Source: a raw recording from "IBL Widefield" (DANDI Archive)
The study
The authors image activity across the dorsal cortex in head-fixed mice doing a visual decision task, comparing Neurexin1-alpha knockouts with wild-type littermates, to study how prior expectations are used. A striped patch appears left or right with a tone; the mouse turns a wheel to centre it. In alternating blocks one side is 80% likely.

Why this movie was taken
One of many sessions, not chosen for what it shows. Awake adult female FD-28, genotype not stated. One-photon widefield GCaMP6 in excitatory (CaMKII) neurons: population activity, not single cells. Both hemispheres, front at top; the picture may be rotated or mirrored. Left: raw 470 nm fluorescence, vessels dark. Right: denoised change from baseline (each pixel's 25th percentile in the clip), blood signals corrected with 405 nm, brighter is more active, rebuilt from 200 components. Clip 0 to 39.71 s, 249 frames (about 0.16 s each, 5 raw frames averaged); fixed contrast; no motion or bleaching correction by the archive editors; scale not recorded. Patch onsets (s, side, contrast): 1.1 R 100%; 4.9 L 25%; then the right-likely block: 8.4 R 25%; 15.0 R 12.5%; 18.0 and 21.5 R 0% (invisible); 24.7 and 27.6 R 100%; 31.6 L 12.5%; 36.2 R 6.25%; 39.2 R 12.5%. Turns start within about 0.2 s of onset, sometimes just before. Water follows 0.2 to 1.0 s after onset, except white noise at 32.6 s.

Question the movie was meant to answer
Does cortical activity change around patch, wheel turn and outcome, where and when, and does it differ between trials?

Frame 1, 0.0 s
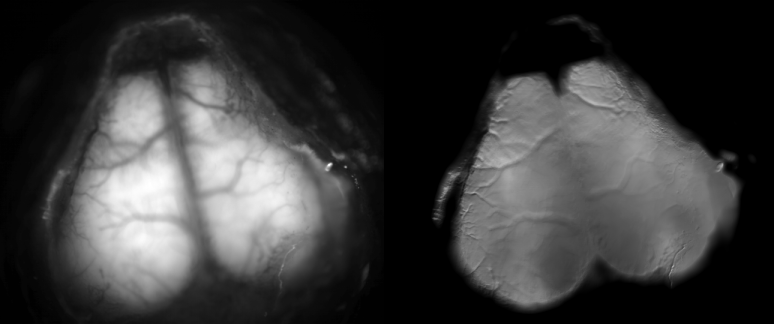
The dorsal cortex of an awake mouse is between events here, about 1 s before the first patch, with modest and uneven activity. Both hemispheres lie open to view on either side of the midline sinus: frontal and motor areas at the front, somatosensory cortex in the middle and to the sides, retrosplenial cortex along the midline, and visual cortex at the back.

When excitatory neurons fire, calcium enters and GCaMP6 brightens. Each pixel pools many cell bodies and much neuropil, and the indicator outlasts the spikes by hundreds of milliseconds. In other mouse work, a patch first drives the visual cortex opposite it, while turning, whisking, licking and arousal recruit motor, somatosensory and retrosplenial areas in both hemispheres. Because turns start so soon after onset here, sensory and movement signals will overlap. The task asks whether block expectation alters these responses; one animal of unstated genotype cannot show what Neurexin1-alpha does.

In the activity map, the posteromedial cortex of both hemispheres, probably medial visual and retrosplenial, is least active, while the frontal and lateral cortex sits somewhat higher, with no sharp focus. This may reflect ongoing arousal or small movements. The relief-like vessel edges suggest slight brain displacement, so fine frontal and lateral detail is not neural.

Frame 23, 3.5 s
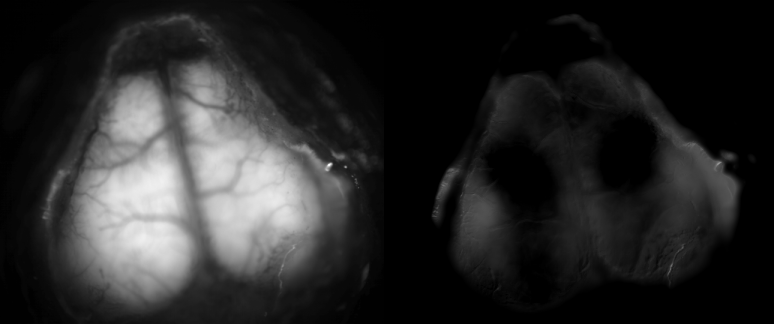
Cortical excitatory neurons fire together across both hemispheres around the first trial, then fall quiet in stages. Retrosplenial and medial visual cortex drop deeply by 1.0 s and are already refilling as the patch arrives at 1.1 s. Retrosplenial cortex reaches half its rise about 0.1 s after onset, somatosensory and frontolateral cortex 0.2 to 0.3 s later, and by 1.8 s activity is up nearly everywhere, most strongly in the somatosensory-motor cortex of one hemisphere. Visual cortex is not the peak, so wheel turning, licking and arousal probably dominate. Its posterior part does rise more in that same hemisphere, opposite the right patch if the picture is not mirrored, so a patch response may be added.

By 2.4 s posterior and medial cortex has faded while frontolateral cortex stays active, perhaps through continued licking or movement. Vessel relief returns with this activity, but slight displacement makes sharp edges rather than such broad brightness.

The quiet then changes place. Retrosplenial and medial visual cortex are almost silent at 3.0 s and refill by 3.2 s, while paired, probably limb-related sensorimotor areas become the lowest by 3.5 s. Limb circuits may be falling silent as the mouse becomes still, though imperfectly corrected blood inflow could deepen the dip.

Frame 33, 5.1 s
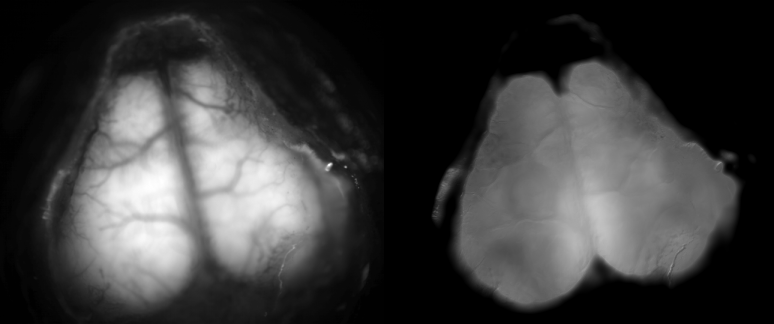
Cortical excitatory neurons show two different bursts here, one between trials and one just after the second patch. By 3.8 s, with no listed patch or reward, the posteromedial cortex of both hemispheres, probably retrosplenial and medial visual, becomes active while the paired sensorimotor areas stay silent. This suggests an internal shift in arousal or a small movement. Vessel relief also returns, so the earlier idea that those areas fall silent because the mouse becomes still is now weaker.

The sensorimotor dips only partly fill by 4.5 s, when the posteromedial cortex brightens a second time before fading at 4.6 s. At 4.8 s activity is low across the whole dorsal cortex, with sensorimotor and frontolateral areas still lowest. IBL mice must hold the wheel still for about 0.4 to 0.7 s before a patch (PMC8137147), which would fit this lull.

Retrosplenial cortex is already brightening at 5.0 s, and by 5.1 s, about 0.2 s after the left 25% patch, activity jumps across both hemispheres, strongest along the posterior midline. Lateral visual cortex is not the peak, so tone, arousal and turn onset probably add to any visual response.

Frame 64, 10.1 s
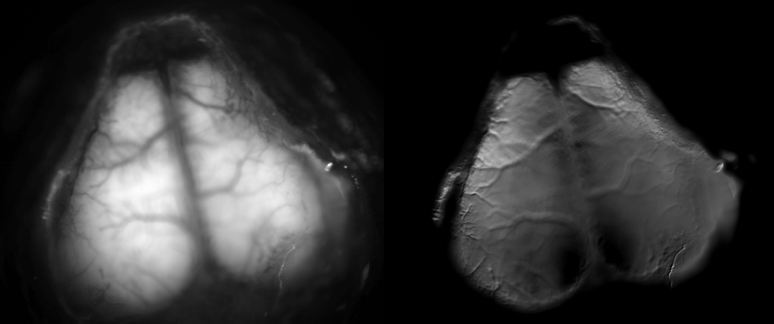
Cortical excitatory neurons repeat a similar sequence in two trials: activity shifts from posterior to frontolateral cortex, then the posterior cortex falls quiet. After the left patch, the midline activity gives way by 5.9 s to frontolateral cortex and a broad, probably somatosensory focus stronger in one hemisphere. The same focus returns in that hemisphere at 9.3 s, about 0.9 s after the right patch. Because it does not switch with patch side, it probably reflects shared actions such as paw use, licking or posture more than the stimulus. Vessel relief accompanies both bursts, so displacement may exaggerate the frontal edges.

The quiet phases differ: at 6.7 s the dip is deepest in one hemisphere's visual cortex, while at 10.1 s it is paired and posteromedial, probably retrosplenial and medial visual. Reduced firing or poorly corrected blood signals could cause either.

Visual cortex in both hemispheres is already relatively active at 7.7 s, before the 8.4 s patch. Its activity at 8.5 s is therefore not clearly evoked; arousal, or possibly anticipation, could contribute.

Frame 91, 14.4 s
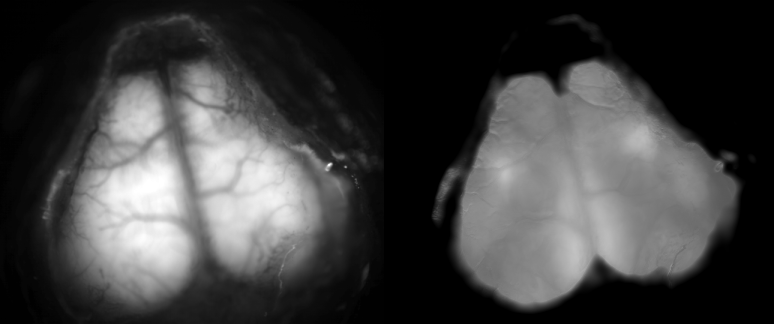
Cortical excitatory neurons keep reorganizing between trials, with no listed patch or reward in this interval. By 10.9 s posteromedial cortex, probably retrosplenial and medial visual, swings from its deep dip to relatively high activity. Such a quick reversal makes slow blood inflow a less likely sole cause of that dip. Paired, probably limb-related sensorimotor areas are active too, more strongly in one hemisphere.

Retrosplenial cortex dips again for a moment at 11.2 s, is active from 11.5 to 12.0 s, and by 12.5 s falls quiet together with visual cortex in both hemispheres. At 13.0 s activity is low and flat, with shallow dips left in posterolateral cortex. Posteromedial cortex brightens at 13.3 to 13.5 s, and at 13.8 s the sensorimotor areas become the quietest part of the cortex, perhaps because the limbs fall still or local inhibition rises.

By 14.4 s, about 0.6 s before the next patch, those dips fill in, while posteromedial cortex and paired anterolateral foci brighten. Weak vessel relief makes displacement an unlikely explanation. Whisker or mouth movement, arousal or anticipation could contribute. As around 3.5 to 3.8 s, posteromedial activation follows sensorimotor quiet, suggesting a recurring internal or behavioural transition.

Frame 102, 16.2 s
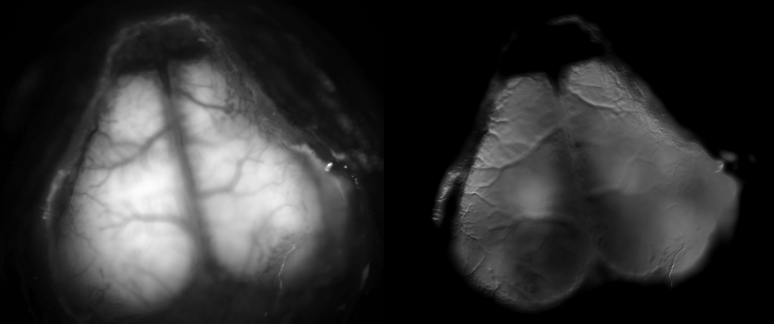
Cortical excitatory neurons fall quiet just before the right 12.5% patch, then fire together across both hemispheres. By 14.7 s the posteromedial activity has collapsed, leaving weaker posterolateral, probably visual, activity. At 15.1 s the cortex is low and fairly even, as at 4.8 s, although one visual pole stays brighter. The turn begins at 14.9 s, before the patch, so this lull does not outlast wheel stillness by much, and the coming rise need not be a reaction to the patch.

By 15.2 s the posterior midline is rising, and at 15.4 s posteromedial and sensorimotor cortex are strongly active together, with a bright lateral focus in one hemisphere. The faint patch evokes no separate visual peak, so turn onset, tone and arousal probably dominate. Within 0.5 s the strongest activity shifts medially into a probably limb or trunk somatosensory focus, with a weaker opposite counterpart, suggesting changing body input or action.

By 16.2 s that focus persists while retrosplenial and visual cortex dip deeply, repeating the post-trial posterior quiet. Vessel relief adds sharp frontolateral edges that are not neural, and blood signals could deepen the dip.

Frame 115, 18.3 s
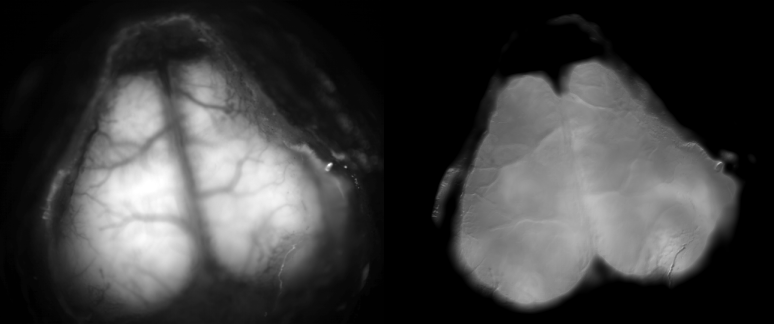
Excitatory neurons in the posterior cortex recover from the post-trial quiet in separate steps, then much of the dorsal cortex activates around a trial with no visible patch. Retrosplenial cortex brightens by 16.5 s, dims again at 16.7 s and recovers by 17.0 s, while the lateral visual cortex of one hemisphere stays deeply quiet throughout and returns only at 17.1 s. Local inhibition or withdrawn visual drive could hold it down; a blood artefact cannot be excluded.

By 17.3 s that visual cortex and retrosplenial cortex are relatively active while the paired sensorimotor areas dip, repeating the opposition seen near 3.8 s. At 17.5 s the quiet moves to the other hemisphere's visual cortex, and retrosplenial cortex dims with it. The two visual cortices are therefore not locked together here, whereas retrosplenial cortex swings on both sides at once.

Retrosplenial cortex peaks at 17.8 s, before the patch, and fades by 18.1 s as visual cortex rises on both sides, so the low pre-patch lull is not a fixed rule. At 18.3 s the midline, lateral somatosensory and visual cortex are all brighter. With 0% contrast, this cannot be a patch response; the turn, tone, arousal or possibly expectation probably drives it, and visual brightening alone does not prove patch detection.

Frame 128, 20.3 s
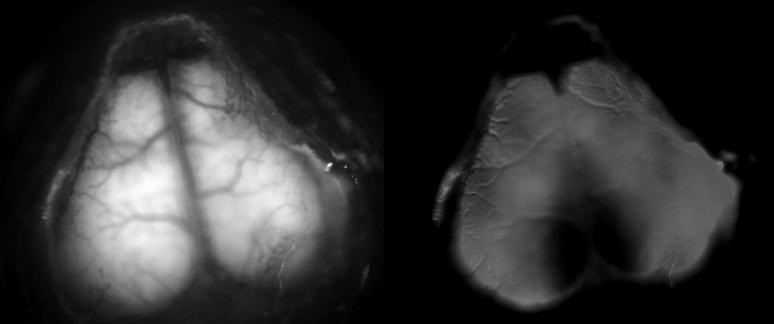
Excitatory neurons carry the invisible-patch trial through the same broad sequence as visible ones: widespread activity, frontolateral activity, then posteromedial quiet. Anterolateral cortex rises in both hemispheres by 18.6 s and stays strong through 19.2 s, probably reflecting licking or facial movement around the water, though vessel relief sharpens its edges. Retrosplenial cortex swings faster beneath this: it fades at 18.7 s and is strongly active again by 19.1 to 19.2 s.

At 19.5 s retrosplenial and visual cortex dip together in both hemispheres while frontolateral cortex is still bright. Retrosplenial cortex refills by 19.9 s, before the visual cortex of one hemisphere. As frontolateral activity fades, a compact, probably limb or trunk somatosensory focus stands out in that hemisphere at 19.9 to 20.0 s, which suggests a local body input or paw adjustment.

Between 20.0 and 20.3 s, paired retrosplenial and medial visual cortex drop again, more steeply. Since no visible patch was shown, loss of patch drive is not needed for this quiet. Its abruptness favours a coordinated drop in firing, perhaps with a change in arousal or posture, over slow blood inflow alone.

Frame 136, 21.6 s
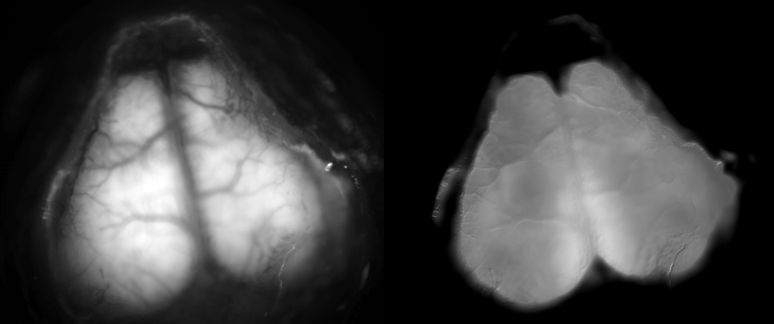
Excitatory neurons in retrosplenial and medial visual cortex swing out of their quiet, settle, then fire strongly in both hemispheres at the second invisible patch. The deep dip of 20.3 s fills in within 0.2 s, partly returns at 20.8 s, and gives way to mild midline activity at 21.0 s. The two dips are about half a second apart and occur on both sides at once. Such fast reversals favour synchronized neural fluctuations over blood flow; in other mice doing a visual task, bilateral fluctuations were strongest near the midline (PMC6510533).

By 21.1 s the cortex is moderate and even. Around onset, at 21.5 s, the midline is already rising while the paired sensorimotor areas are lower, more clearly in one hemisphere. Retrosplenial cortex then jumps by 21.6 s, with a weaker rise elsewhere, resembling the response at 5.1 s. A visible patch is thus unnecessary for this pattern; tone, turn onset or arousal probably drives it, and expectation remains possible.

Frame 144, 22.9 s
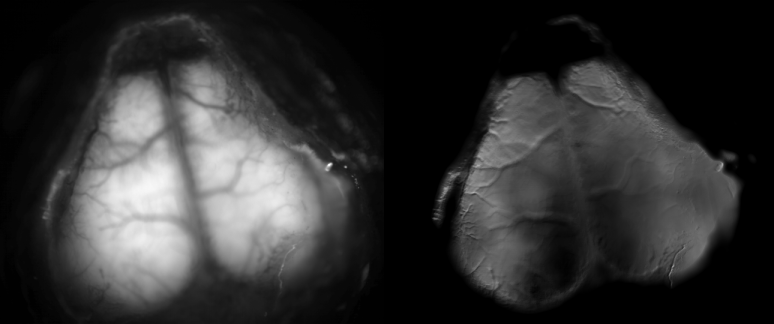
Excitatory neurons carry the second invisible-patch trial from midline activation to frontolateral activity and then a stepped posterior quiet. At 21.8 s, retrosplenial cortex stays active while compact, probably somatosensory or motor foci light up laterally in both hemispheres, suggesting that body input or action joins the early midline response. By 22.1 s the midline has faded and frontolateral cortex dominates, as around other water times.

Retrosplenial cortex then dips three times in both hemispheres, at 22.3, 22.6 and 22.9 s, partly refilling between. At 22.7 s the paired limb-related areas are among the quieter ones, one with a ring of low activity around a brighter core. The third plunge is the deepest and takes in medial visual cortex. This repeats the alternation after the previous trial and supports recurring synchronized fluctuations.

Vessel relief is stronger in the first and last dips than between them, so small movements may accompany these swings. The slight displacement it implies is too small to make such smooth, paired dips by itself, but arousal or blood changes linked to movement could contribute.

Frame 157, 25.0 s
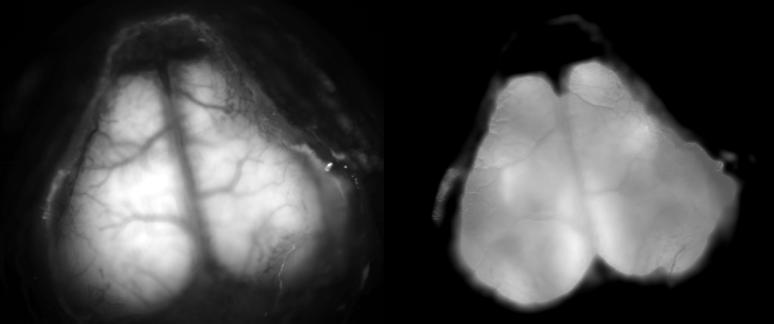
Excitatory neurons rebound from the posterior quiet, fall silent in a different pattern, then fire strongly across both hemispheres around the full-contrast right patch. By 23.2 s retrosplenial cortex has refilled and a compact, probably limb or trunk somatosensory focus lights up in one hemisphere, lasting through 23.5 s and suggesting a local body input. At 23.7 s retrosplenial and visual cortex burst while sensorimotor cortex is already falling.

At 24.0 s the paired sensorimotor areas and one hemisphere's lateral visual cortex are deeply quiet while the midline is relatively spared. Vessel relief is weak in this dip but strong in the burst before it, so displacement is an unlikely cause. Retrosplenial cortex flares at 24.2 s, drops deeply at 24.5 s, and has refilled by 24.7 s, leaving the cortex fairly even around onset.

By 25.0 s retrosplenial cortex leads a broad rise, with lateral, probably somatosensory or motor, foci. The resemblance to 21.6 to 21.8 s suggests a shared tone, action or arousal component. The visual pole of one hemisphere, opposite the patch if the picture is not mirrored, also rises more than twice as much as the other, as it tended to around the full-contrast patch at 1.1 s but not the invisible ones. This favours a patch response within the broad burst.

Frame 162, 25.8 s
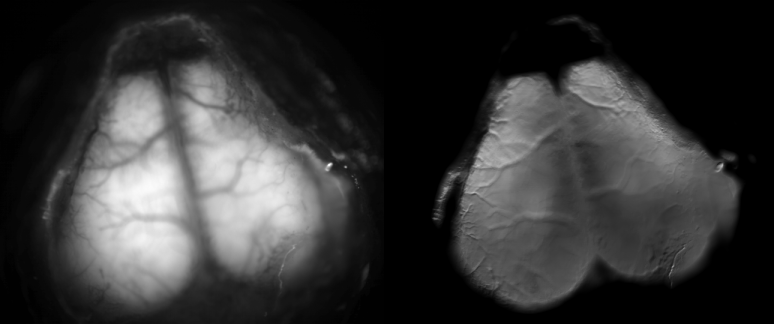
Excitatory neurons carry the full-contrast trial through the same broad sequence as the invisible ones. At 25.1 s the retrosplenial cortex is still active while paired anterolateral foci, probably mouth, whisker or motor areas, brighten sharply beside a more medial, probably somatosensory, focus in one hemisphere. By 25.3 s the midline has faded and those foci persist, which fits licking or facial movement just after the water. The strong patch adds no separate stage, but the visual pole that rose more at 25.0 s peaks at 25.1 s and remains brighter than its opposite, so a visual response is probably embedded in the burst.

Between 25.3 and 25.5 s the signal falls across the posterior and medial cortex; retrosplenial cortex partly recovers at 25.6 s, then drops again by 25.8 s. This quiet differs from earlier ones: it extends forward into paired strips beside the midline, probably medial motor cortex, and one hemisphere's posterior cortex is lower. Firing may be withdrawn as the action ends. Strong vessel relief shows accompanying movement, but the slight displacement it implies sharpens edges and cannot account for so broad a drop; blood changes could still contribute.

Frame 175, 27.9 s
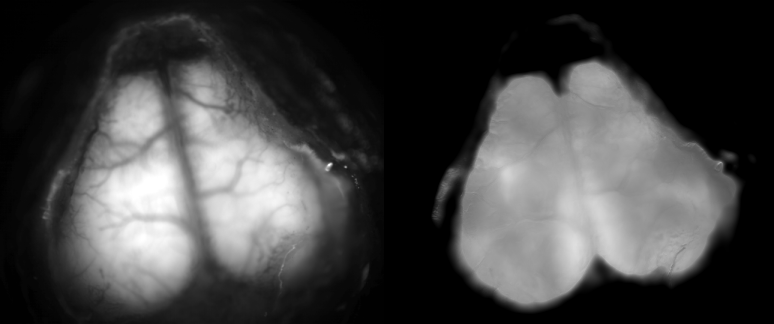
Excitatory neurons finish the post-trial quiet in stages, then fire across both hemispheres around the second full-contrast right patch. By 26.1 s the deepest silence has moved to the opposite hemisphere's visual cortex, so the asymmetry I noted at 25.8 s was transient; retrosplenial cortex is low as well. By 26.4 s a compact, probably limb or trunk somatosensory focus flares in that hemisphere, with a faint opposite counterpart, while its lateral visual cortex stays quiet. Body input or a paw adjustment could drive the focus; vessel relief has weakened, making displacement an unlikely cause.

Activity evens out by 26.9 s, then retrosplenial and medial cortex rises by 27.2 s as paired sensorimotor areas dip. This opposition persists at 27.5 s, as the turn begins just before the patch, so the patch arrives without a uniform lull and with visual cortex already active on both sides.

By 27.9 s, about 0.3 s after onset, the sensorimotor dips have filled, retrosplenial cortex leads and lateral foci brighten with little relief. Lateral visual cortex again is not the peak, so a shared tone, action or arousal component probably dominates. The same visual pole that rose more at 25.0 s again gains more than its opposite, a small sign of a patch response.

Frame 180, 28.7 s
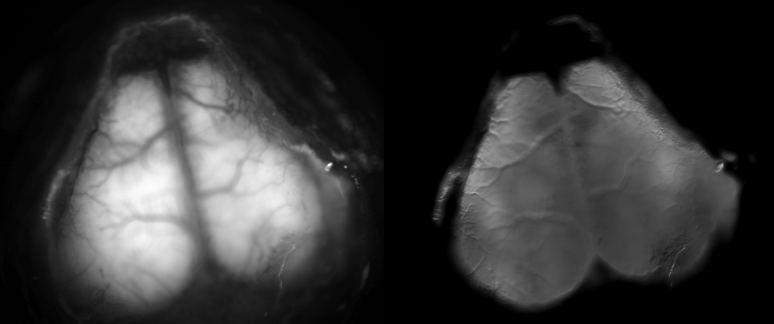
Excitatory neurons in retrosplenial cortex swing from the most active to the quietest part of the cortex within about 0.3 s, then the quiet spreads across both hemispheres. At 28.0 s, 0.4 s after the full-contrast patch, the midline peaks amid a broad rise. By 28.2 s its posterior end has faded while more anterior midline cortex stays active, and frontolateral cortex brightens, probably with licking or facial movement.

At 28.3 s retrosplenial cortex forms a deep paired dip, as it did about 0.8 s after the second invisible patch. Local inhibition or withdrawn input after the burst could cause this reversal. Vessel relief is strong, so movement accompanies the dip, but its smooth, bilateral shape and depth are far more than such slight displacement could produce, which favours neural change; some blood contribution remains possible.

The dip partly refills by 28.5 s as surrounding activity falls. At 28.7 s posterior cortex is low and more even, and paired, probably medial motor areas are quiet again, as at 25.8 s, while lateral somatosensory activity persists in one hemisphere.

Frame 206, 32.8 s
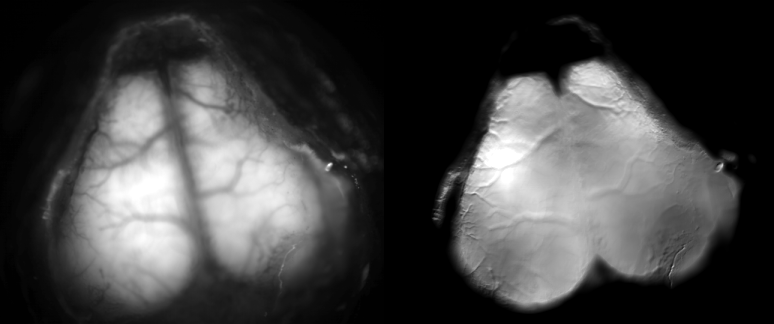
Excitatory neurons in posteromedial cortex repeat the quiet-and-rebound cycle between trials, then the error trial ends in rising activity. Retrosplenial cortex plunges to near-silence at 28.8 s, about 0.5 s after its previous dip, with medial motor cortex and one hemisphere's visual cortex also low. At 29.3 s a compact, probably limb or trunk somatosensory focus flares in one hemisphere, with a faint opposite counterpart. Retrosplenial cortex bursts at 29.6 to 29.8 s, is deeply silent again with medial visual cortex at 30.1 s while posterolateral cortex is spared, and by 30.6 to 30.7 s is among the most active areas. Vessel relief is weak at 30.1 and 30.7 s, so displacement does not explain that swing.

The left patch does not meet an even lull: activity is falling at 31.4 s, and by 31.5 s retrosplenial cortex is in another dip while visual cortex stays relatively active. Retrosplenial cortex rebounds by 31.7 to 31.9 s. Frontolateral activity is already up at 32.2 s, before the white noise, so the noise did not start it; action or facial movement probably did. Retrosplenial cortex dips modestly at 32.3 s. By 32.8 s frontolateral activity is stronger, especially in one hemisphere, and medial cortex is brighter too. Continued movement, arousal or an error response could contribute, though vessel relief sharpens the frontal edges.

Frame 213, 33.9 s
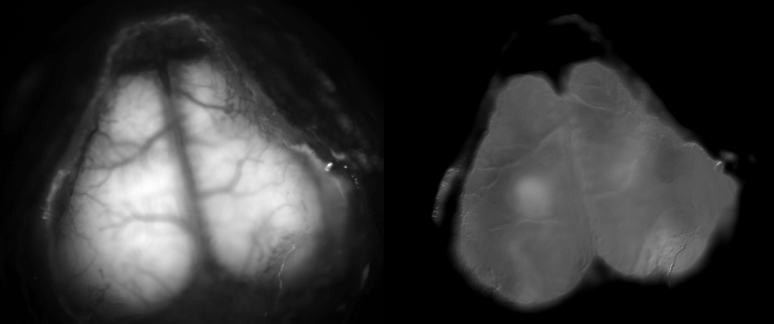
Excitatory neurons shift their activity after the error from frontolateral cortex to paired, probably limb or trunk somatosensory foci, while the rest of the cortex quiets. Frontolateral activity fades from 33.0 s as a focus grows just behind it in one hemisphere and sharpens by 33.3 s. Its counterpart opposite stands out by 33.6 s. Both outlast the fall in vessel relief, so displacement does not explain them. A paw adjustment or posture change after the failed turn could supply the body input. Both fade by 33.9 s, the counterpart further.

No deep retrosplenial dip appears in these frames, unlike after several rewarded trials; lateral visual cortex only dims modestly. The missing reward and its licking could matter, but one error cannot show that.

By 33.8 s, part of the visual cortex brightens in each hemisphere, as a curved band in one and a patch in the other, persisting at 33.9 s. Changing visual input, perhaps from eye movement, or spontaneous activity could produce this.

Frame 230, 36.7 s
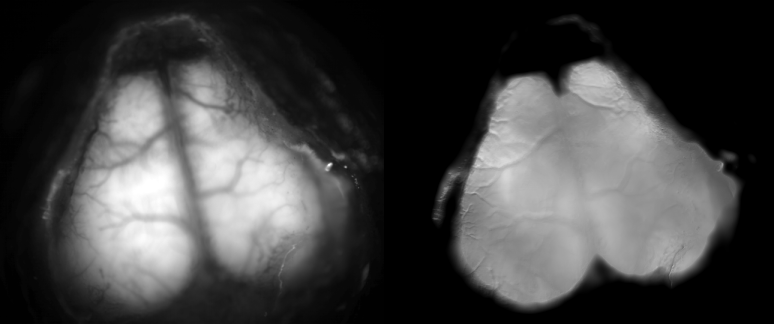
Excitatory neurons swing from near-silence across the dorsal cortex to a broad burst around the faint right patch. Paired, probably limb-related sensorimotor areas, which held the bright foci after the error, are deeply quiet by 34.4 s. At 34.6 s retrosplenial and visual cortex are active against this silence, the opposition seen at 3.8 s. By 34.9 s the sensorimotor quiet has widened and the rest of the cortex has dimmed too. It deepens as vessel relief weakens, so displacement is not the main cause; local inhibition after the burst, or a synchronized drop in firing during stillness, could be.

By 35.2 s activity rebounds, led by retrosplenial cortex, too quickly for blood flow alone. The error is thus followed by a deep quiet after all, but a sensorimotor one, like that at 24.0 s.

Activity is more even at 35.7 s, but retrosplenial and medial visual cortex dip deeply at 36.0 s and are already refilling at the 36.2 s onset, while lateral visual cortex is relatively bright. This patch therefore meets neither a lull nor midline activation. By 36.7 s nearly everything rises, frontolateral cortex most, though relief sharpens its edges. With no separate visual peak, action, licking or arousal probably dominates.

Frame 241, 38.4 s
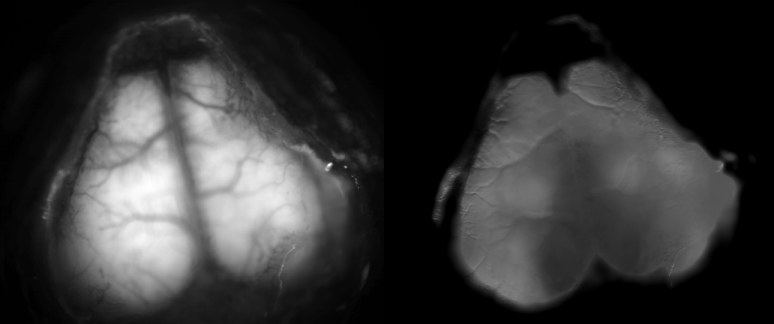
Excitatory neurons leave the faint-patch trial in stages, then retrosplenial cortex swings from burst to deep quiet with no listed event. At 37.0 s a compact, probably limb or trunk somatosensory focus flares in one hemisphere, with a weaker opposite counterpart, as posterior and medial motor cortex dim. By 37.3 s the lateral visual cortex on the stronger side is deeply quiet. It stays low at 37.5 s while retrosplenial cortex recovers first, the order seen after the 15.0 s trial.

By 38.1 s retrosplenial cortex peaks in both hemispheres, well after the possible water window, so patch, turn onset or reward need not trigger this burst. An arousal shift, small movement or spontaneous synchrony could.

By 38.4 s it collapses into a deep dip reaching forward along the midline, leaving paired somatosensory foci standing out. Relief is only modest, so the reversal probably reflects withdrawn firing, perhaps through local inhibition. This resembles 28.0 to 28.3 s, so that burst-to-dip sequence was not necessarily trial-driven.

